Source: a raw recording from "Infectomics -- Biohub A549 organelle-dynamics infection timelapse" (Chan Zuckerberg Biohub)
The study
The archive images live A549 human lung adenocarcinoma cells carrying fluorescent organelle reporters, in 3D over time on the Mantis label-free and light-sheet microscope, uninfected or infected with Zika or dengue virus. With this marker, uninfected control and dengue fields are listed, 12 each.

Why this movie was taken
It is one of many fields collected to record organelle dynamics during infection, not chosen for what it shows. The well received dengue virus at MOI 5. Top panel: light-sheet fluorescence, green = TOMM20 (mitochondria). A viral sensor (magenta) is listed, but this well shows only background there, so its cells appear to lack it; no channel reports which cells are infected. Bottom panel: label-free phase of the same field, one plane. There are 50 frames, 28 min apart, from 4.5 h to 27.37 h after infection (taking the archive's 'hours post perturbation' as the first frame); 0.189 µm per pixel. The fluorescence is a projection that may not span the cells' whole depth, shown with gamma 0.7 and fixed contrast; the brightest parts can saturate. Bleaching, drift and focus are uncorrected. Other fields of this well may overlap and are not independent replicates.

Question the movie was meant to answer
What, if anything, changes in the mitochondria and in the cells' appearance in phase over these hours after dengue virus was added?

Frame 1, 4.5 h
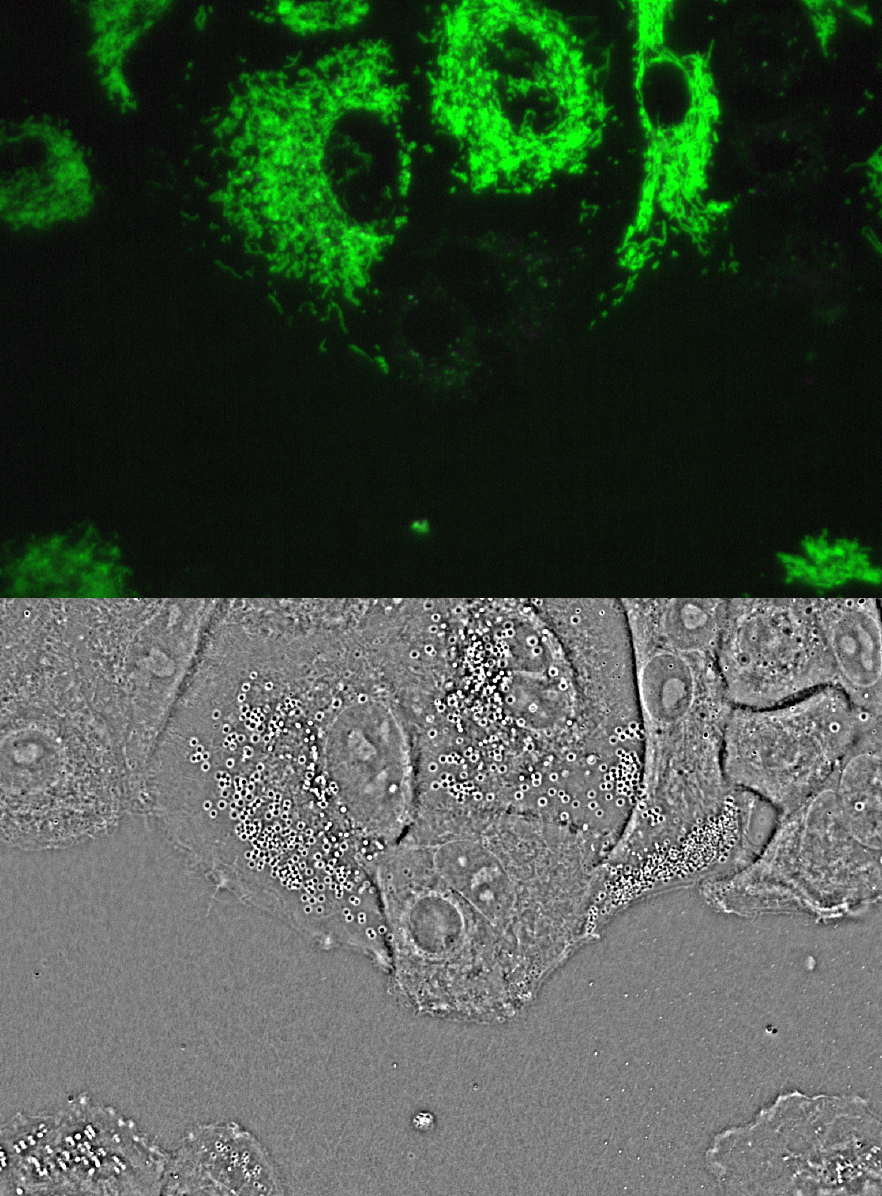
These A549 cells, an epithelial line with some type II alveolar character, form an island with a free edge on bare substrate. TOMM20 is a receptor of the protein import complex in the mitochondrial outer membrane, so the reporter outlines mitochondria, which normally travel on microtubules and balance fusion against DRP1-driven fission. Dengue replicates on remodelled ER membranes, close to mitochondria. In other work its NS4B protein elongated mitochondria, its protease cleaved mitofusins, and infection triggered breakdown of lipid droplets, so both network shape and droplet load are worth following.

At 4.5 h, viral entry and first translation are probably under way, with little replication yet, but nothing here identifies infected cells. The mitochondria look healthy: the brightly labelled cells pack short rods and threads around their nuclei, with a few separate filaments reaching the thin periphery. The cell region with two nuclei at the island's front has very weak TOMM20 signal yet looks intact in phase, so it probably expresses little reporter rather than lacking mitochondria. Several cells hold dozens to hundreds of refractile round bodies, probably lipid droplets, though phase alone cannot exclude other vesicles. Their neighbours hold few, so the cells already differ before any late viral effect. Nuclei and nucleoli appear intact, and the cells are well spread.

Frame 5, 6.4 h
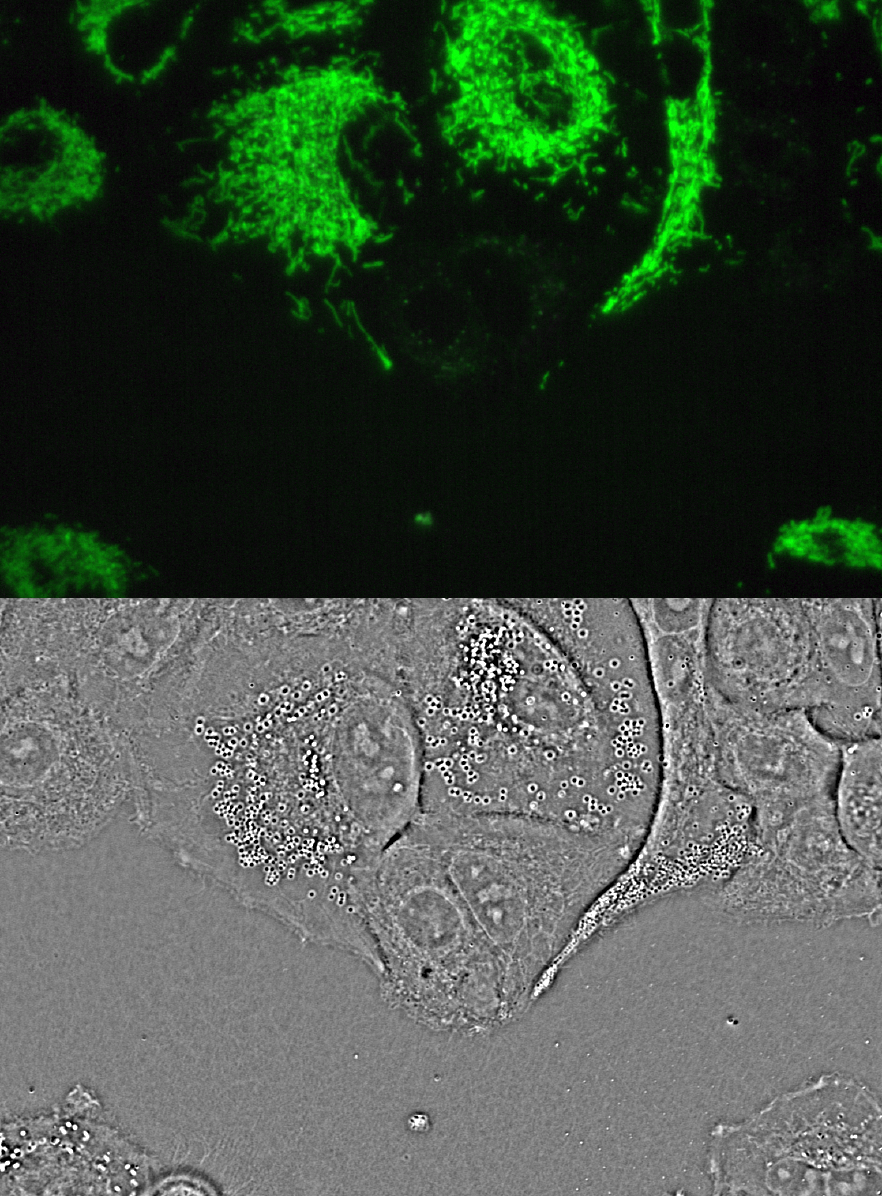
The narrow, droplet-rich cell is remodelling its shape, and its mitochondria follow. It pushes a tapered process along the flank of the front cells, its tip advancing roughly 15 µm in two hours. Its mitochondria, first spread across a broad base, become a slim bundle of threads aligned with the process, and a few separate rods travel ahead of it. Microtubules reorienting along the new axis probably guide them, while the narrowing cytoplasm squeezes them together, so this alignment need not mean more fusion or a viral effect. Refractile bodies crowd into the process too.

Cells to its right shift against one another, and one briefly extends a finger-like protrusion that is gone by 5.9 h, consistent with ordinary motility. At the lower left, a previously spread cell has rounded, leaving fine fibres on the substrate; mitotic entry is likely, but detachment is possible. The other bright cells keep dense networks of rods and threads and many droplets, so neither widespread fragmentation nor droplet loss is evident.

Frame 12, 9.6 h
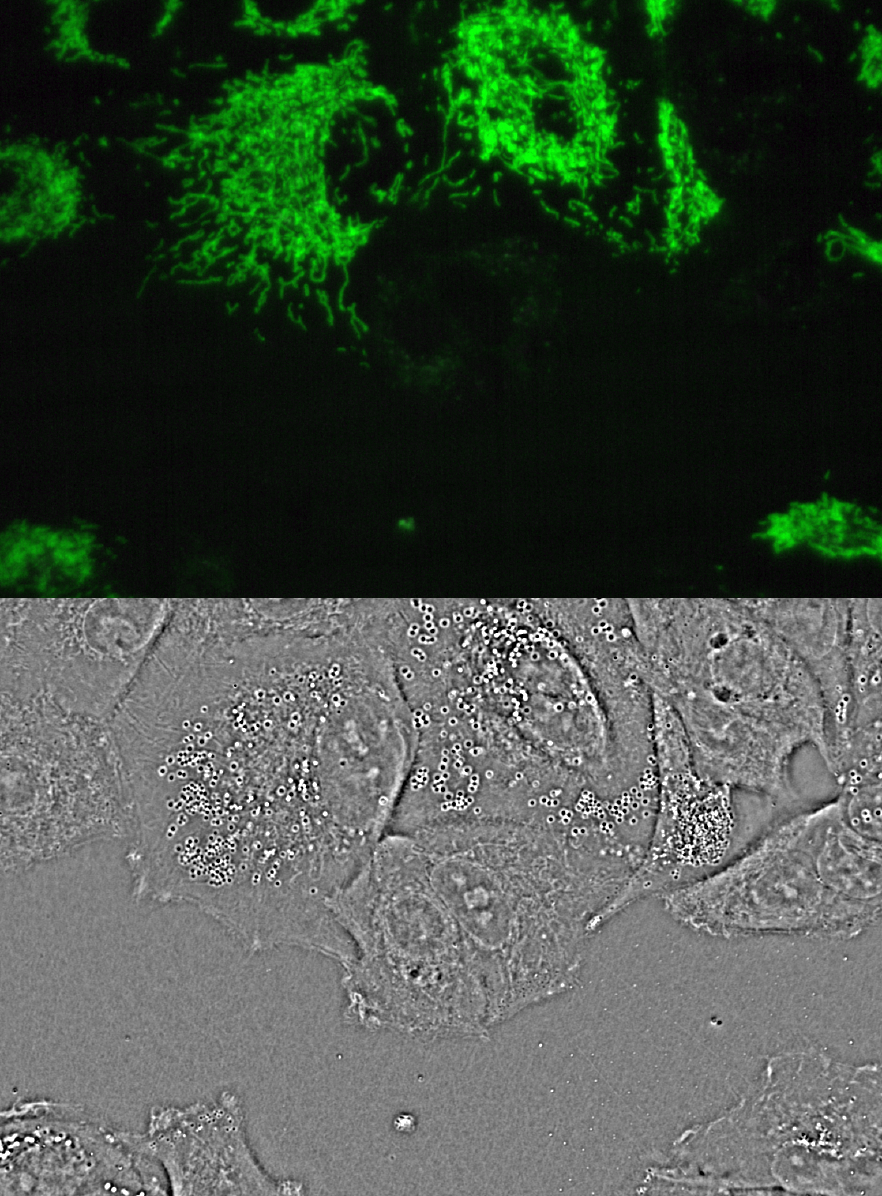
The narrow cell reverses its extension and pulls its contents back toward its body, as its nuclear region slides out of view by about 8 h. Mitochondria leave the tip first, within about an hour, while the membrane there is still active and briefly ruffles near 7.3 h. By 9.6 h mitochondria and refractile bodies sit together in a compact mass, and only a thin, shortened tail remains. Retrograde, probably dynein-driven transport plus actomyosin retraction would explain this, and it supports the earlier alignment being a reversible effect of cell shape.

In the two large bright cells, the mitochondria loosen at the network's edge: more long, separate threads fan outward, strongest by 9.6 h, as the left cell broadens its lamella. Outward kinesin transport, or fusion outpacing fission, are both plausible. NS4B-linked elongation would fit too, but spreading or focus could look similar, and infection status is unknown. Droplets shift position without obvious loss.

Cells at the margins are probably dividing. The rounded cell at lower left has flattened again by 6.8 h; its droplet-rich neighbour then rounds with retraction fibres at 7.8 h and re-flattens by 8.7 h. At the right edge a labelled cell rounds and blebs at 6.8 h and has re-spread by 7.3 h. Such brief, reversible rounding fits mitosis better than detachment or death, though daughters are not clearly resolved.

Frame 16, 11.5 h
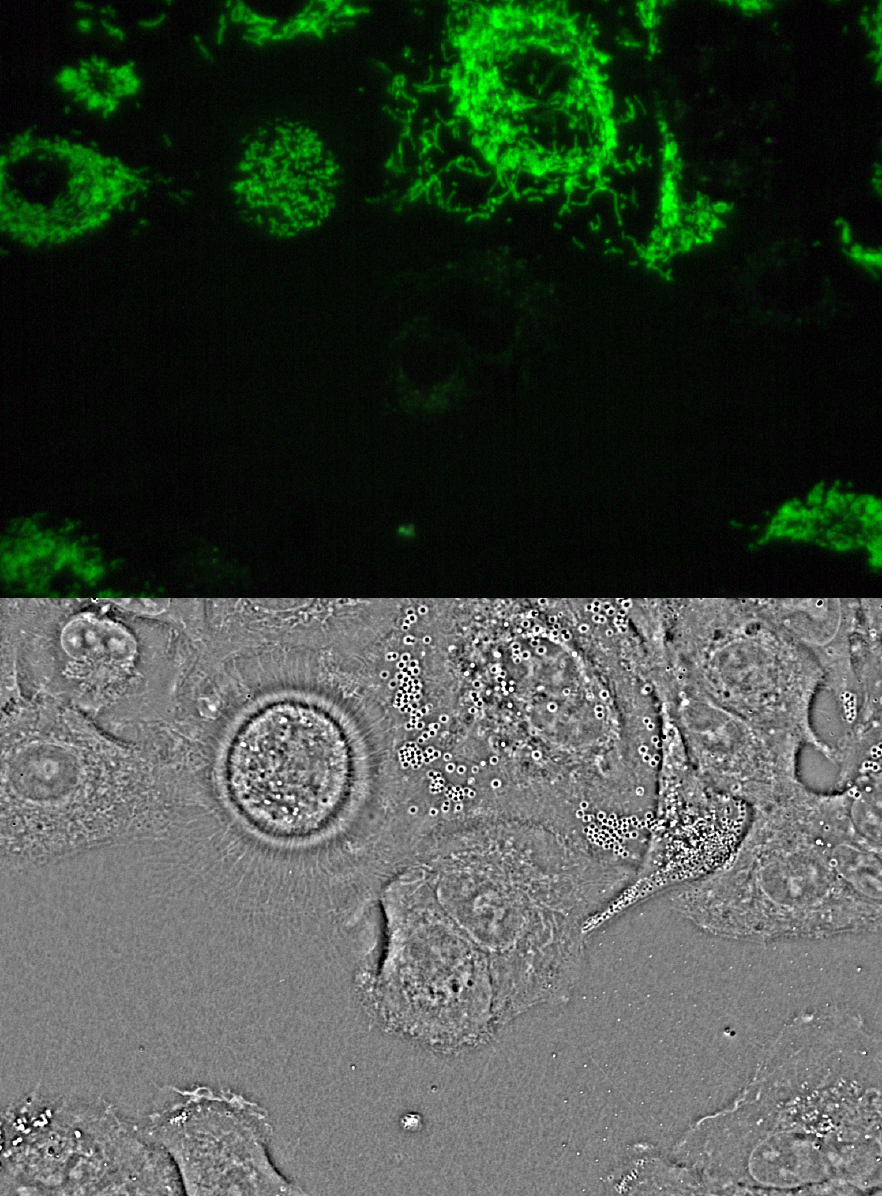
The large droplet-rich cell on the left is probably entering mitosis. Through 10.6 h it stays spread, with long mitochondrial threads; by 11.0 h it has pulled in to an oval, and by 11.5 h it is a sphere ringed by radiating retraction fibres still anchored to the substrate. Its mitochondria switch within the same 28 min to short rods dispersed through the cytoplasm. In other cells, CDK1–cyclin B activates DRP1 fission, helping partition mitochondria between daughters. Chromosomes are not visible, so viral or stress-induced fragmentation remains possible, but the smooth outline and adjacent cells' intact networks argue against it.

At the upper left, another cell rounds and blebs at 10.6 h, then flattens as a small cell with a compact mitochondrial ring, possibly a daughter whose sister is out of view.

The other large bright cell keeps its droplets and long peripheral threads. In the narrow cell, refractile bodies refill the tail while labelled mitochondria mostly stay in the body, so the two can move separately.

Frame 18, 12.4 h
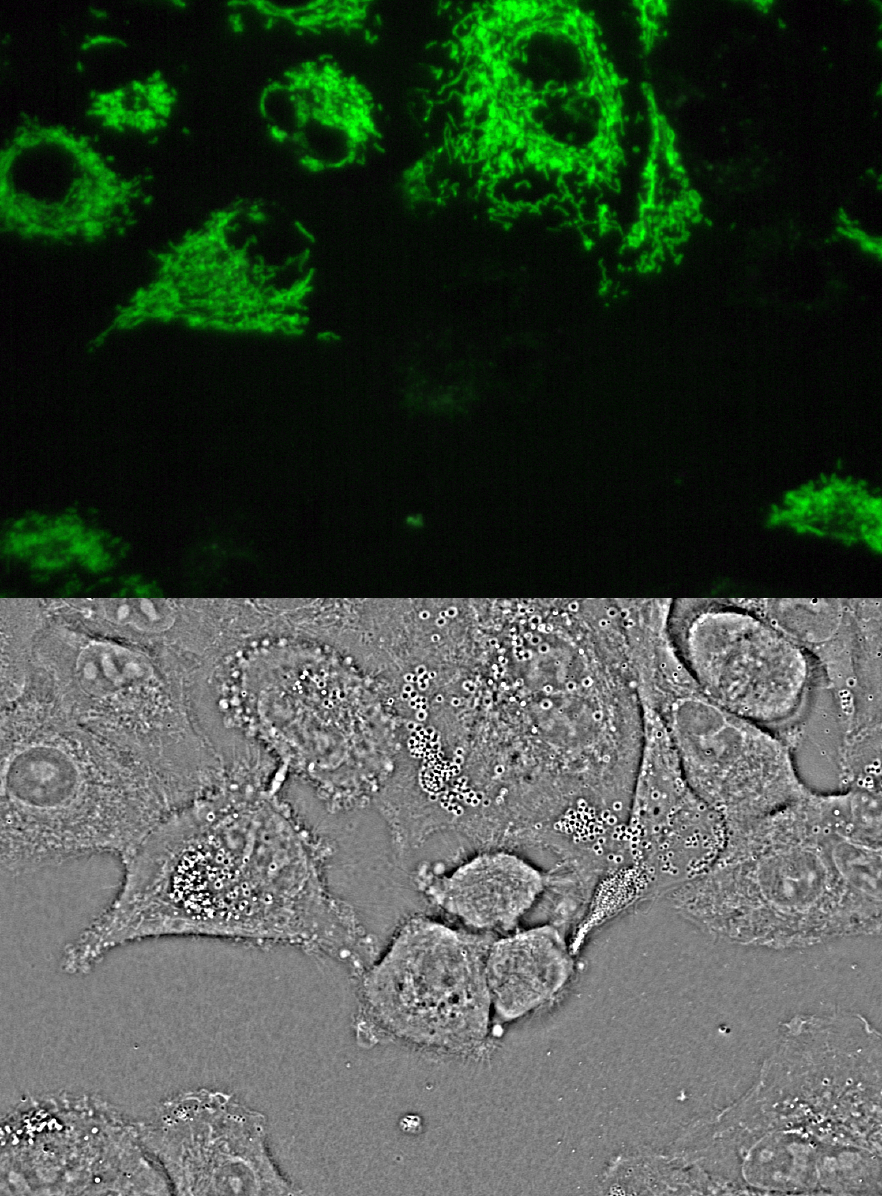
The large droplet-rich cell completes division, confirming that its rounding and mitochondrial fragmentation were mitotic. By 12.0 h it has become two rounded daughters, both inheriting labelled mitochondria; by 12.4 h they have spread and remain joined by a thin bright bridge, probably the midbody. Their short rods have lengthened into threads within an hour, most clearly in the lower daughter. Falling CDK1 activity, which relieves DRP1-driven fission and lets fusion reconnect the network, would explain this. That daughter also shows the denser droplet cluster, so inheritance may be uneven, though one phase plane cannot settle it.

The weakly labelled front region, treated earlier as one unit with two nuclei, now looks like two cells: both contract by 12.0 h, the right one ringed by retraction fibres, and three bodies are present by 12.4 h, so the right one probably divided. Another dim cell, at the upper right, rounds up. These divisions show continued cycling but not infection status. The narrow cell's body re-spreads, its mitochondria extending with it.

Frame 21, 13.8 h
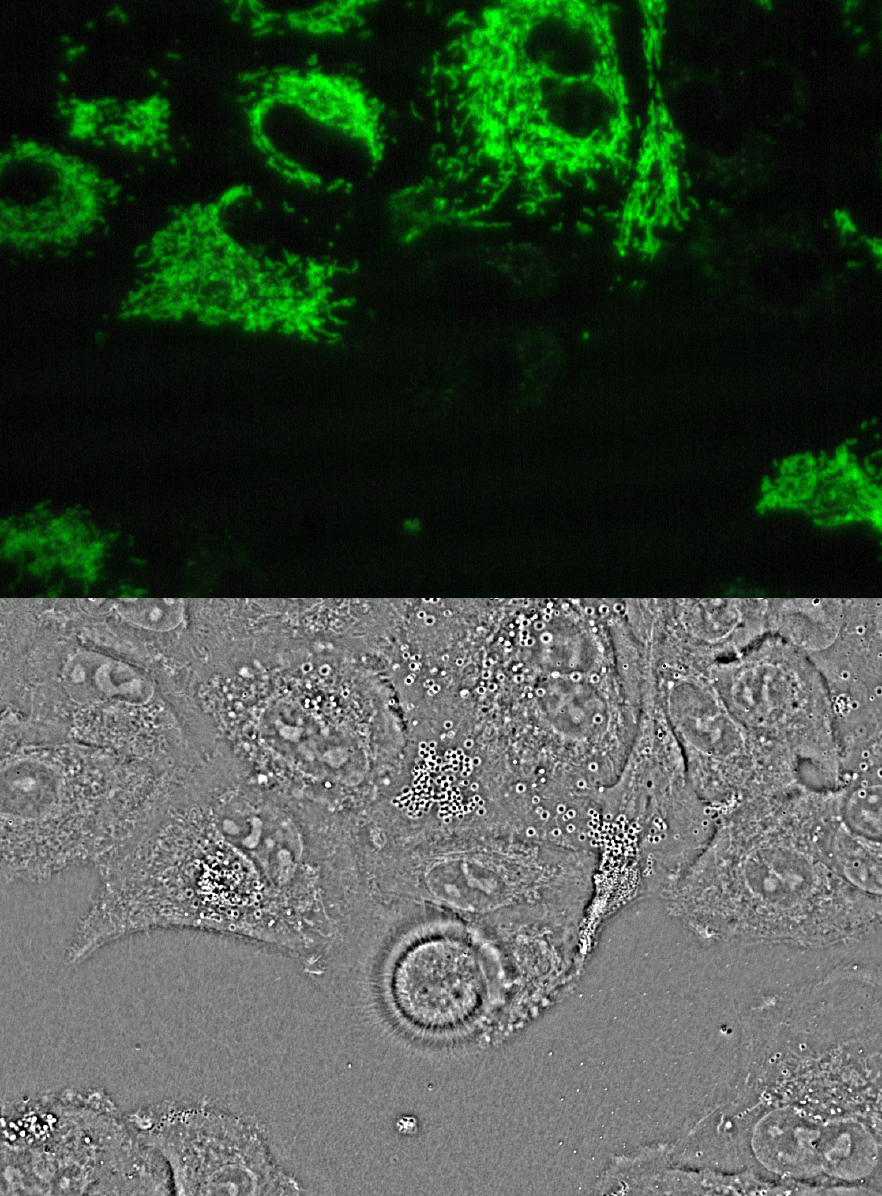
The cells that divided are re-entering interphase, and another begins to round. In the large droplet-rich cell's daughters, the bridge is no longer visible by 12.9 h, the membranes flatten, and nuclei with several nucleoli reappear as rRNA transcription presumably resumes. The upper daughter's mitochondria wrap around its enlarging nucleus, while the lower daughter's spread toward its free edge as threads and rods. Its dense droplet cluster persists beside the nucleus, strengthening the case for uneven inheritance.

The upper-right dim cell splits in two by 12.9 h, confirming mitosis. At the front, all three cells flatten by 13.4 h; then within 28 min the left one becomes a sphere ringed by retraction fibres. It is probably entering mitosis, which fits it being the undivided neighbour.

The narrow cell slims again and refractile bodies crowd its tail; those at the large binucleate cell's edge gather into a cluster. Networks elsewhere stay intact, so no general virus-like change is evident.

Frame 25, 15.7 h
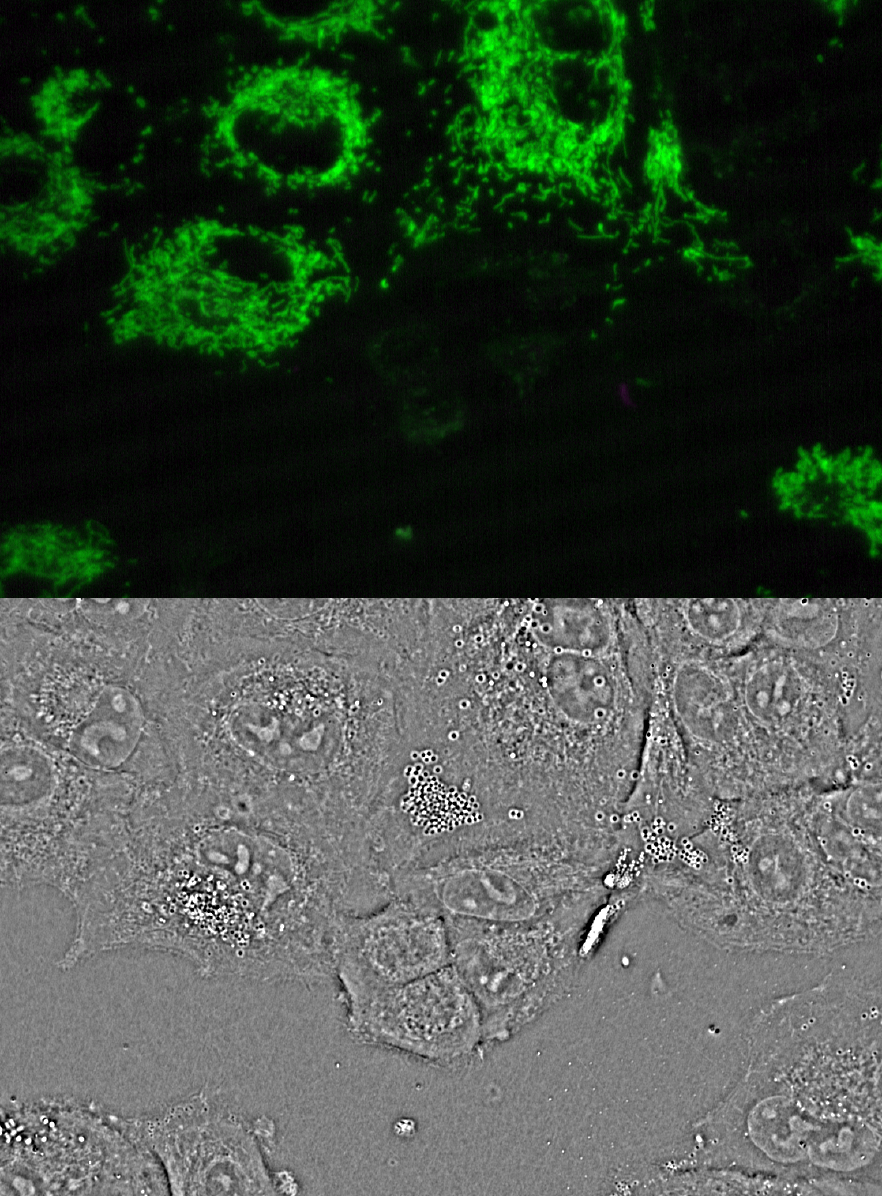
The last front cell completes division, confirming that its rounding was mitotic: two daughters sit side by side by 14.3 h and flatten against their neighbours by 15.7 h. Both carry faint TOMM20 signal, supporting low reporter expression rather than missing mitochondria.

The large droplet-rich cell's daughters rebuild interphase mitochondrial layouts. In the lower one, mitochondria massed on one side of the nucleus reach around it as a thin strand by 14.8 h and nearly enclose it by 15.2 h, while the upper one's crescent becomes a ring. Transport along re-forming microtubules, with cell spreading, probably drives this. The lower daughter's droplets also loosen from their tight cluster.

The narrow cell's tail thins and leaves a highly refractile remnant, possibly a shed retraction fragment, while droplets gather nearer its body and mitochondria fan sideways by 15.7 h. The binucleate cell's separate peripheral mitochondria are somewhat shorter than near 11.5 h, averaging about 2.5 µm at 14.8–15.2 h against about 4 µm, but threads remain at 15.7 h; slightly more fission or less fusion is possible, as is a change in focus. No shared, virus-like change appears.

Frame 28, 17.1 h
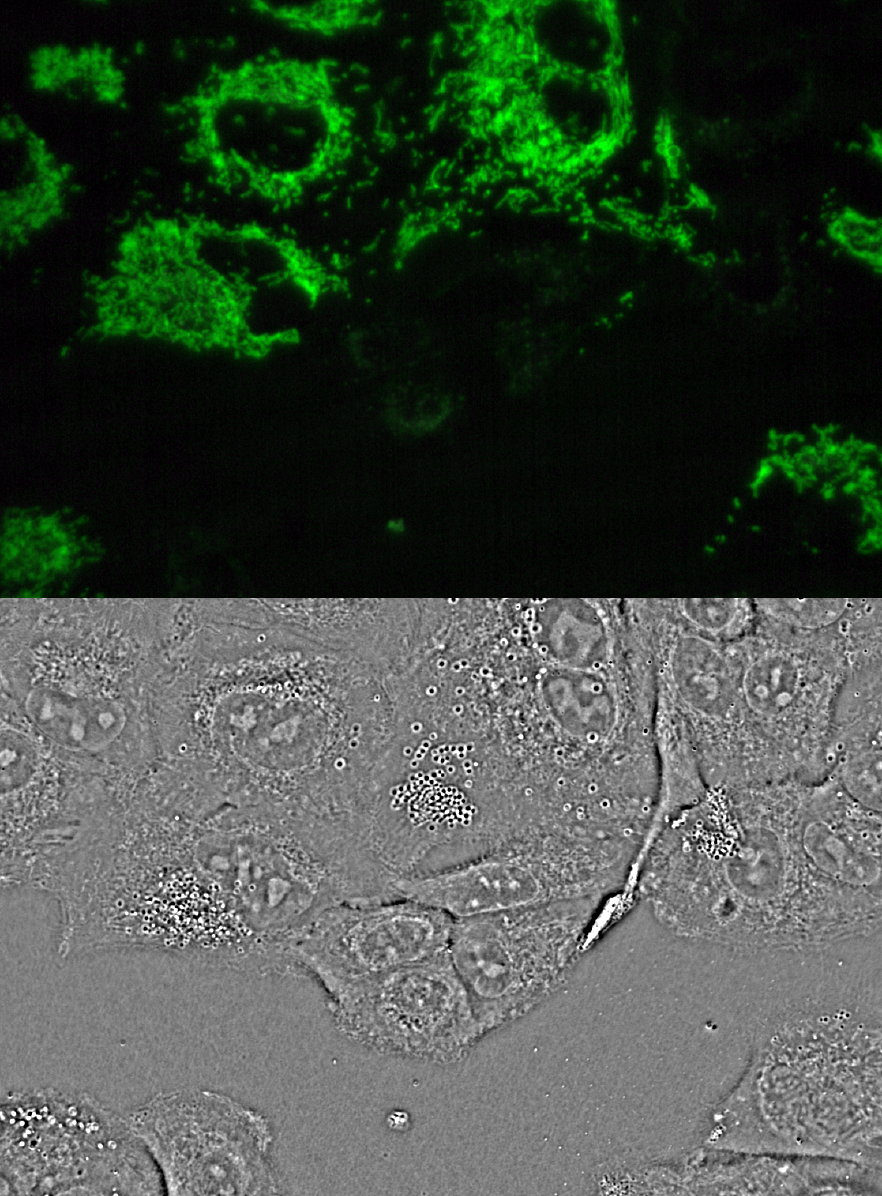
The large droplet-rich cell's lower daughter is sorting its organelles to one side. From 16.2 to 17.1 h, mitochondria clear the region overlying its nucleus and the ring opens into a horseshoe, while the dense network and droplet cluster shift together away from the nucleus, toward the outer flank. The network stays threaded, so this is rearrangement rather than fragmentation, probably as the cell repolarises its microtubules and moves its nucleus. The upper daughter keeps its ring.

The binucleate cell's peripheral mitochondria stay a mixture of short rods and threads with no steady trend: separate pieces average about 2 µm at 16.6 h and 3 µm at 17.1 h. Fission and fusion probably continue side by side, and one cell of unknown infection status cannot implicate dengue.

The narrow cell has thinned to a strand continuous with the refractile remnant, so that is better read as its attached tail tip than a shed fragment. The nearby droplet cluster now sits against the neighbour's nucleus, making its ownership uncertain. The front daughters' nuclei are clearer, fitting continued return to interphase.

